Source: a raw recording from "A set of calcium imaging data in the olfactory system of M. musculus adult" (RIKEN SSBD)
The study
In vivo two-photon GCaMP imaging of the adult mouse olfactory system, covering sensory neuron cell bodies, their axon terminals in glomeruli, and mitral/tufted cells. It compares activity during nasal airflow (natural breathing, artificial sniffing or continuous flow) and during odors at several dilutions.

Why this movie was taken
It is one of many odor trials, recorded as a narrow, fast-scanned strip (about 28 Hz) to follow single sniff cycles. The mouse is tracheotomized, with artificial sniffing, one cycle per 0.6 s (inferred). GCaMP3 reports calcium in mitral/tufted cells, probably dendrites in glomeruli (inferred). The odor is valeraldehyde 1:100 (inferred from the file label) for 12 s; onset at about 55 s is inferred, not recorded. Both panels show the same 290 x 24 µm strip, 0.66 µm per pixel. Top: fluorescence (gray). Bottom: dF/F against the mean of 48-53 s, blurred; black no change, red to yellow to white increasing, blue to cyan decreasing. Frames are 0.100 s apart, each the mean of 3 scans, from 48.0 to 75.8 s of an 81 s recording. Motion and bleaching are not corrected and detector offset is not subtracted. The trial was not chosen for its content and may be uneventful.

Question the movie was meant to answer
Does fluorescence in this strip change around the odor period, and if so where, when and in which direction?

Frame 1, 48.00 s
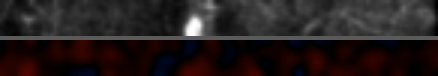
Mitral and tufted cells, the olfactory bulb's output neurons, carry the GCaMP3 here, and the strip probably crosses their dendritic tufts in the glomerular layer. In the mouse, sensory neurons sharing one odorant receptor converge on one or a few glomeruli per bulb and release glutamate onto these tufts. Periglomerular and short-axon cells add local and lateral inhibition, so an odor can raise calcium in one glomerulus and lower it in its neighbour. Because sensory neurons also respond to airflow itself, each artificial sniff can drive the circuit without odor; GCaMP3 decays over hundreds of milliseconds, so cycles 0.6 s apart would partly blur together. Valeraldehyde, an aldehyde that typically recruits many dorsal glomeruli, will test which tufts are added to or subtracted from that rhythm.

For now the network appears to be at its pre-odor baseline. Diffuse neuropil with fine, dendrite-like processes fills much of the strip, and one compact body about 11 µm wide, cut by the strip's edge, far outshines it; it is probably a strongly expressing tufted-cell soma, though brightness alone does not mean activity. The dF/F is weak, patchy and mostly slightly positive, without a glomerulus-shaped focus, which fits noise, sniff phase or slight bleaching relative to the 48–53 s mean.

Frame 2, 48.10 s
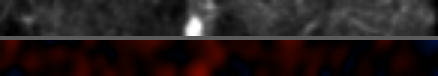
The mitral/tufted network is still at its pre-odor baseline, with no convincing calcium event in this tenth of a second. The weak dF/F patches have mostly rearranged: several slightly negative spots have faded and others have appeared elsewhere. GCaMP3 releases calcium over hundreds of milliseconds, so a real calcium signal should largely persist from one frame to the next. This quick turnover therefore points mainly to photon noise in dim neuropil.

The strongest change is a modest rise at the flank of the bright, probable tufted-cell soma. Calcium could be entering that cell or a neighbouring dendrite at the start of a sniff, but a slight brain movement at such a steep brightness edge would produce the same signal. A sniff-driven input would be expected to return about every 0.6 s and involve glomerular neuropil too, which one frame cannot show.

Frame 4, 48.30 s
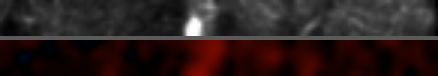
Calcium is probably rising slightly in the bright, probable tufted-cell soma and the dimmer processes beside it, before any expected odor. Unlike the flickering patches elsewhere, this weak positive dF/F has lasted from 48.10 s and grown into a continuous band about 25 µm wide, as GCaMP3's slow kinetics would predict. Bleaching would not produce a rise over 0.2 s. The soma's outline holds still and its opposite flank shows no matching loss, which argues weakly against sideways brain movement, but a small shift in depth could still brighten the cell and its processes together.

Neuropil on the processes' side has also turned mostly faintly positive, while the other side remains more mixed. One possibility is that airflow-driven sensory input is depolarizing one group of tufts more than its neighbours, opening voltage-gated calcium channels and NMDA receptors. A decline and return at about 0.6 s intervals would support a sniff response; so far only a rise is visible.

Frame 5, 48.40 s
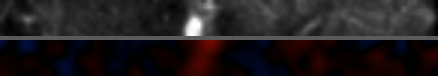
Calcium in the tufts on the processes' side has slipped from about 5% above its pre-odor mean at 48.30 s to about the mean, and the area just beyond the bright soma has dipped slightly below it. The fall is small, and GCaMP3 is not too slow for it: in heart-muscle cells its signal decays in roughly 0.2 s [PMC4630588], so part of a weak transient can clear within 0.1 s. The tissue barely moved sideways, although a slight change in depth cannot be excluded from one frame.

The probable tufted-cell soma and its adjoining processes remain weakly positive but have also begun to dim, so they may be falling with the neuropil. Rise and fall together are what a brief pulse of airflow-driven sensory input would produce, with pumps and exchangers lowering calcium once glutamate release wanes. Only one possible wave has been seen, so my airflow suggestion at 48.30 s is neither weakened nor confirmed; a return about 0.6 s later would support it.

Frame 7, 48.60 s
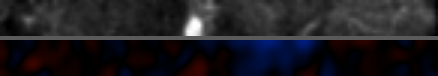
Tufts in one patch of neuropil between the bright soma and the oblique process have fallen about 5% below their pre-odor mean, probably as calcium clears between sniff-driven inputs. The faint dip of 48.40 s widened to about 60 µm and then deepened, while weak patches elsewhere kept rearranging. That width fits one mouse glomerulus, whose median effective diameter is about 78 µm [PMC12686850] and whose tufts share sensory input. Because the reference averages several sniff cycles, a negative value may simply be the trough between inputs; periglomerular inhibition could also contribute, but is not needed to explain it. The flanking neuropil stays near baseline, which argues against movement of the whole tissue, though a change in depth remains possible.

The processes beside the soma dropped from about 13% above their mean at 48.30 s to baseline by 48.50 s, in step with the patch, so they probably belong to the same wave of calcium. The soma stays only weakly positive. A rebound within the next few tenths of a second, repeated about every 0.6 s, would support sniff coupling.

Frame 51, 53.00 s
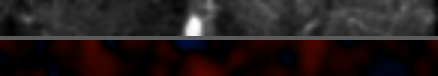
Tufts in the neuropil between the soma and the oblique process are pulsing with the artificial sniff before any odor. The patch rebounded from its 48.60 s trough to a crest near 48.8 s and has crested about every 0.6 s since, with swings of roughly 5% either side of its mean; it fell below the mean around 52.70 s and is rising to another crest at 53.00 s. The processes beside the soma pulse in phase, and the soma does so more weakly.

This regular wave probably reflects airflow itself. Sensory neurons respond to nasal pressure changes as well as odorants [PMC8007577], so each cycle can release glutamate onto these tufts, with calcium partly clearing before the next. The neuropil on both flanks swings by less than about 1%, so the rhythm is confined to one glomerulus-sized territory and its adjoining cell. Whole-tissue movement should also modulate the sharp dendrites beyond the oblique process, and it does not; local depth movement remains possible.

The soma also dimmed slowly, lowest near 50.3 s, and recovered by about 52 s without its neighbours following, so that change is not part of the sniff wave. Any odor response must be judged against this ongoing rhythm.

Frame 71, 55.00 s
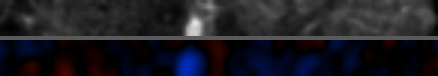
The middle neuropil, between the soma and the oblique process, is still pulsing with airflow, and no odor response can be recognized at the inferred onset. Its tufts crested near 53.1, 53.7, 54.3 and 54.9 s, with troughs between, and by 55.00 s they are falling again. The steady 0.6 s spacing fits sensory input renewed by each artificial sniff, while the flanking neuropil stays almost flat.

A separate, brief movement disturbed the strip at 54.70 s. The probable tufted-cell soma reached farther into the strip and brightened, while a compact spot elsewhere along the same cut edge appeared and vanished within about 0.2 s. Two separate structures entering and leaving together point to tissue displacement rather than simultaneous firing. The neuropil rhythm passed through this moment with its timing unchanged, so the two should be kept apart.

The soma then dimmed to about 9% below its mean by 55.00 s while its adjoining processes stayed slightly positive. Residual displacement is the simplest cause because this cell is cut by the strip's edge; falling calcium could contribute, but the dimming began before the expected odor.

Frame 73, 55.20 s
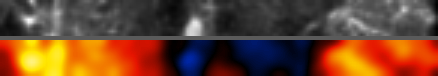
Valeraldehyde is probably now exciting mitral/tufted dendrites in at least two separate glomerular territories, the first convincing odor response in this strip. Calcium rose across about 100 µm of neuropil on one side of the bright soma by 55.10 s and kept climbing. Beyond the oblique process, a second territory about 75 µm wide was only weakly positive at 55.10 s, then rose steeply. Fine dendrites brightened in place while the soma stayed put, and the rise built over successive frames, so movement cannot readily explain it. Sensory axons are presumably releasing glutamate, depolarizing the tufts and opening NMDA receptors and voltage-gated calcium channels. The roughly 0.1 s lag could reflect receptors of different sensitivity, or stronger local inhibition in the later territory.

Between them, the airflow-driven neuropil is about 5% below its mean, but its rhythm last bottomed at 54.6 s, so a trough is due now and says nothing yet about odor. Valeraldehyde evidently does not excite these tufts strongly. Whether lateral inhibition reaches them will show at their next crest, expected near 55.5 s. The soma's dip was already present at 55.00 s.

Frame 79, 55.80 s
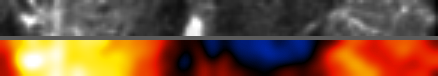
Valeraldehyde is now driving the two glomerular territories in time with the artificial sniff. Dendrites in the stronger territory peaked around 55.30–55.40 s, partly lost signal by 55.60 s, then climbed above their first peak by 55.80 s. The second territory kept falling until 55.70 s and has only just turned upward. Each territory's second rise began about 0.6 s after its first, and the roughly 0.1 s lag in rise onset recurred, so it may reflect differences in receptor sensitivity or local inhibition. Each inhalation presumably renews glutamate release onto tufts still holding calcium, so responses summate in the stronger territory.

Neuropil between them has missed its airflow crest. Every pre-odor cycle lifted these tufts above their mean, and the next crest was due near 55.5 s; instead they only approached the mean at 55.30 s and have stayed about 5% below it. Their loss of the airflow response within the first odor sniff, without visible displacement, makes inhibition recruited by the excited neighbours plausible. It could act on the tufts or reduce transmitter release from their sensory axons; direct antagonism of this glomerulus's receptor by the odorant is another possibility.

The soma's dip has faded to slightly above its mean, giving no sign of sustained inhibition there.

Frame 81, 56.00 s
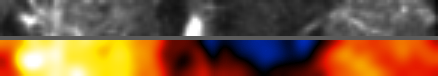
Tufts in both glomerular territories are at or just past the crest of the second sniff response, but the two are already changing differently with repetition. Calcium in the stronger territory crested at 55.90 s about 108% above its pre-odor mean, higher than its first crest near 83%, as expected if a renewed input adds to calcium that has not cleared. The second territory crested at the same time at only about 46%, below its first crest near 61%, so its response is shrinking by the second sniff. Receptor adaptation or presynaptic inhibition of its sensory axons could do this. The two crest almost together, so the 0.1 s lag applies at most to when their rises begin.

Neuropil between them has again failed to produce its airflow crest, due near 56.1 s, and remains 5–6% below its mean. Its calcium did not dip further at its neighbours' peaks, so any inhibition is steady across the sniff rather than locked to those peaks. The soma is modestly above its mean, within the range it reached before odor, and so shows no clear odor response.

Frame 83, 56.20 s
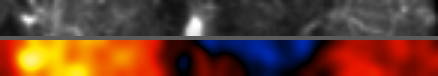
Calcium is clearing from the tufts in both glomerular territories as the second odor-driven sniff response wanes. The signal fell steadily through 56.10 and 56.20 s while the dendrites and soma kept their places, so movement is an unlikely cause. This decline comes about 0.6 s after the previous one, strengthening the case for sniff coupling. Sensory glutamate release has probably dropped between inhalations, perhaps helped by presynaptic and periglomerular inhibition, letting pumps and exchangers outpace calcium entry.

The stronger territory still holds substantial calcium, most of it around its brightest dendrites, onto which the next sniff could add. The second territory has dropped to a weaker positive level, with its oblique dendrite fading too, so less carries over there.

Neuropil between them has now passed a second expected airflow crest without rising, and has sunk slightly further, to about 8% below its mean. It shows no rebound as its neighbours decline, so whatever removed its airflow response outlasts each odor pulse, as slowly decaying presynaptic inhibition or continuous interneuron drive would. The soma still shows no clear response.

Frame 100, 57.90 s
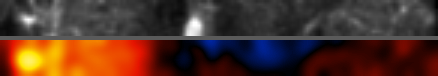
The two odor-driven glomerular territories have diverged: tufts in the stronger one keep responding strongly to each sniff, while those beyond the oblique process retain only small pulses. The stronger tufts crested near 56.5, 57.1 and 57.7 s and were falling again by 57.90 s. A thin dendrite crossing the strip there brightened along its length with the last sniff. Crests in the stronger territory have dropped from about 108% above baseline at 55.9 s to 66%, whereas those in the second have dropped from about 46% to 10%.

Such unequal loss argues against bleaching. Receptor adaptation or presynaptic inhibition could weaken the second input first, as could a fall in odor concentration. Glutamate input to mitral/tufted dendrites can itself adapt over successive inhalations, differently between glomeruli [PMC8059884], so the loss need not arise in the tufts.

The neuropil between them remains below its mean, reaching about −10% near 57.4 s. It has missed three further airflow crests or shown only weak ones; the small recovery at 57.80 s falls near the phase of its pre-odor crests, so it is probably residual airflow drive under steady suppression.

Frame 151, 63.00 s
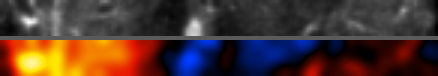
Tufts in the stronger glomerular territory are still responding to valeraldehyde sniff by sniff about 8 s after its inferred onset. They crest around 62.4–62.5 s, fall to a trough at 62.8 s and are rising again by 63.00 s. That trough lies nine 0.6 s cycles after the one at 57.4 s. Such sustained excitation makes a large fall in odor concentration a less likely reason for the second territory's loss. That territory has adapted rather than fallen silent: its tufts keep a small pulse on each sniff, from near baseline to about 9% above it, clearest in one bright dendrite. Receptor adaptation or presynaptic inhibition fits this better.

Neuropil between the territories stays about 5% below its pre-odor mean on average. A weak 0.6 s wave has returned there, about half its pre-odor size and at its former phase, so airflow input probably still arrives but is held down while the odor lasts.

The probable tufted-cell soma is now dimmer and stays below its pre-odor mean throughout the cycle. Sustained inhibition lowering its resting calcium is possible, but so are bleaching and slow drift in depth. Sharper dark gaps among the strong tufts, and a persistent gain beside the oblique dendrite, hint at drift.

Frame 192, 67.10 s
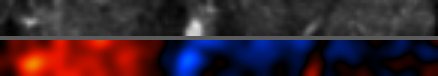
Tufts in the stronger glomerular territory are still following the sniff as the odor's inferred end at about 67 s arrives. They crested around 66.6–66.7 s and fell to a trough by 67.0–67.1 s, seven 0.6 s cycles after the 62.8 s trough. Compared at the same sniff phase, 66.6 s against 63.0 s, these tufts have lost almost no calcium, so adaptation has nearly levelled off. This fall therefore need not mean valeraldehyde has gone; a missing or smaller next rise would. Fine dendrites also blurred in both territories by 67.0–67.1 s, so a shift in depth may deepen the trough.

The second territory made one more weak pulse around 66.7–66.8 s, then fell slightly below baseline. Neuropil between the territories was lowest at 66.6 s, as its neighbours crested, and least negative around 66.8–66.9 s. That order could suggest prompt lateral inhibition, but these tufts pulsed at the same phase before odor, so the simpler reading is their own airflow rhythm, reduced in size and still held below its mean. The soma stays low throughout, so bleaching, drift and steady inhibition remain unresolved.

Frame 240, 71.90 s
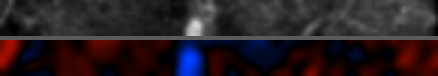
As the odor ends, the middle neuropil is released from suppression while the stronger territory's response decays. The stronger tufts made no crest when the next was due near 67.2 s, then gave shrinking pulses near 67.7, 68.3 and 68.9 s, and by 71.90 s they lie near their pre-odor level. Odor clearance probably ended the response, with residual odor or slow receptor deactivation sustaining the last small pulses. The second territory stays near baseline.

Neuropil between the territories rose above its mean by 67.30–67.40 s and overshot, cresting near 68.0, 68.6 and 69.2 s at about 21, 17 and 15%, against 5–7% before odor. Its rhythm then settled to roughly its old size, with crests near 71.0 and 71.6 s and a trough at 71.90 s. Loss of the airflow rhythm with odor and its rebound at the end support odor-driven inhibition, of the tufts or of their sensory axons. A tissue shift of about 1 µm around 67.6–68.2 s, which also brought a fine process into view at the stronger territory's outer edge, may have enlarged the overshoot, but the rise began before it.

The soma stays low without odor, which favors drift or local bleaching over odor-driven inhibition.

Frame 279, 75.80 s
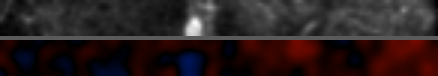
The middle neuropil has resumed its airflow rhythm, and the network otherwise keeps its post-odor baseline. Tufts in the stronger territory stay near baseline with only faint, patchy fluctuations, so the large valeraldehyde response has not returned.

Neuropil between the territories was about 8% above its mean at 75.20 s, slightly below it by 75.40–75.60 s and up again by 75.80 s. This 0.6 s swing, of about the same size as before odor, implies that sensory input driven by nasal airflow again reaches these tufts. The processes beside the soma pulse with it, and the soma does so more weakly. The second territory rises faintly with the last two crests but has been almost flat since the odor ended. The soma's brightening and the sharper dendrites at these crests leave room for a small depth movement, yet movement alone would not easily spare both flanking territories. The return of a rhythm that was halved during odor keeps odor-driven inhibition the best explanation for its loss.

The soma's apparent recovery since 71.90 s is mostly sniff phase: at the matching phase, 75.50 s, it remains nearly as low.

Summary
Sensory axons release glutamate onto mitral/tufted dendrites in glomeruli, and GCaMP3 reports the resulting calcium. Before odor (48–55 s), one territory about 60 µm wide, between the bright, probable tufted-cell soma and the oblique process, pulsed about 5% either side of its mean every 0.6 s, probably driven by nasal airflow; its neighbours stayed within about 1%. From about 55.1 s, valeraldehyde probably excited the two flanking territories. The stronger one, on the other side of the soma, grew to a second crest near 55.9 s, about 108% above baseline, then eased to a fairly stable rhythm with crests of 50–70% until about 67 s. The second, beyond the oblique process, was highest on its first sniff and fell to small pulses of about 10% by 57.8 s. The middle territory lost its airflow crests from the first odor sniff and averaged about 5% below its mean during odor, its rhythm halved overall. After 67 s the stronger territory fell, with smaller pulses until about 69 s, and was near baseline by about 70 s. The middle territory rebounded, cresting about 21% above its mean near 68.0 s, before its old rhythm returned.

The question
The movie answers yes for place, timing and direction, but only partly for cause. Fluorescence rises strongly in the territory on one side of the soma from about 55.1 to 67 s, and in the territory beyond the oblique process mainly for the first 1–2 s. It decreases between soma and oblique process, chiefly by loss of rhythmic crests rather than a deep fall: single dips such as 48.60 s are ordinary troughs, but the absent crests at 55.8–57 s are not. The 55.80 s frame shows all three behaviours; 57.90 s shows the divergence; the frames from 68.0 to 68.6 s show the rebound. Three other trials of the same odor at this site repeat all three patterns, so they are not accidents of this trial. Onset and sniff times were inferred, movement is uncorrected, and no blank trial was available, so odor specificity is unproven.

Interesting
1. The two excited territories adapt unequally: by the second sniff one has grown while the other has shrunk, and by three seconds the second keeps only small pulses. I am confident of the divergence, not its cause. Receptor adaptation or presynaptic inhibition could do this; glutamate input to mitral/tufted dendrites can itself adapt differently between glomeruli [PMC8059884]. Imaging sensory axon terminals across dilutions, with and without GABA-B block, would help separate these.

2. Sniff-rate pulses in the stronger territory continue briefly after 67 s but shrink over about 2 s. Residual odor or slow receptor deactivation could sustain them. I am fairly confident they occur; their cause is open. A photoionization detector and recorded airflow, with sniffing paused at odor offset, would test this.

3. Valeraldehyde suppresses the airflow rhythm of the middle territory, which overshoots when odor ends. I am fairly confident of this pattern: it repeats in four trials, and the near-flat neighbours argue against whole-tissue movement, although a shift of about 1 µm near 68 s may enlarge the overshoot. The mechanism is open. Lateral inhibition of the tufts is one candidate, but in other work suppressed mitral/tufted calcium was nearly always matched by reduced glutamate input [PMC8059884], so inhibition of sensory axons or receptor antagonism by the odorant is equally possible. Imaging glutamate and calcium together here, with airflow stopped and with short-axon or periglomerular cells silenced, would decide.

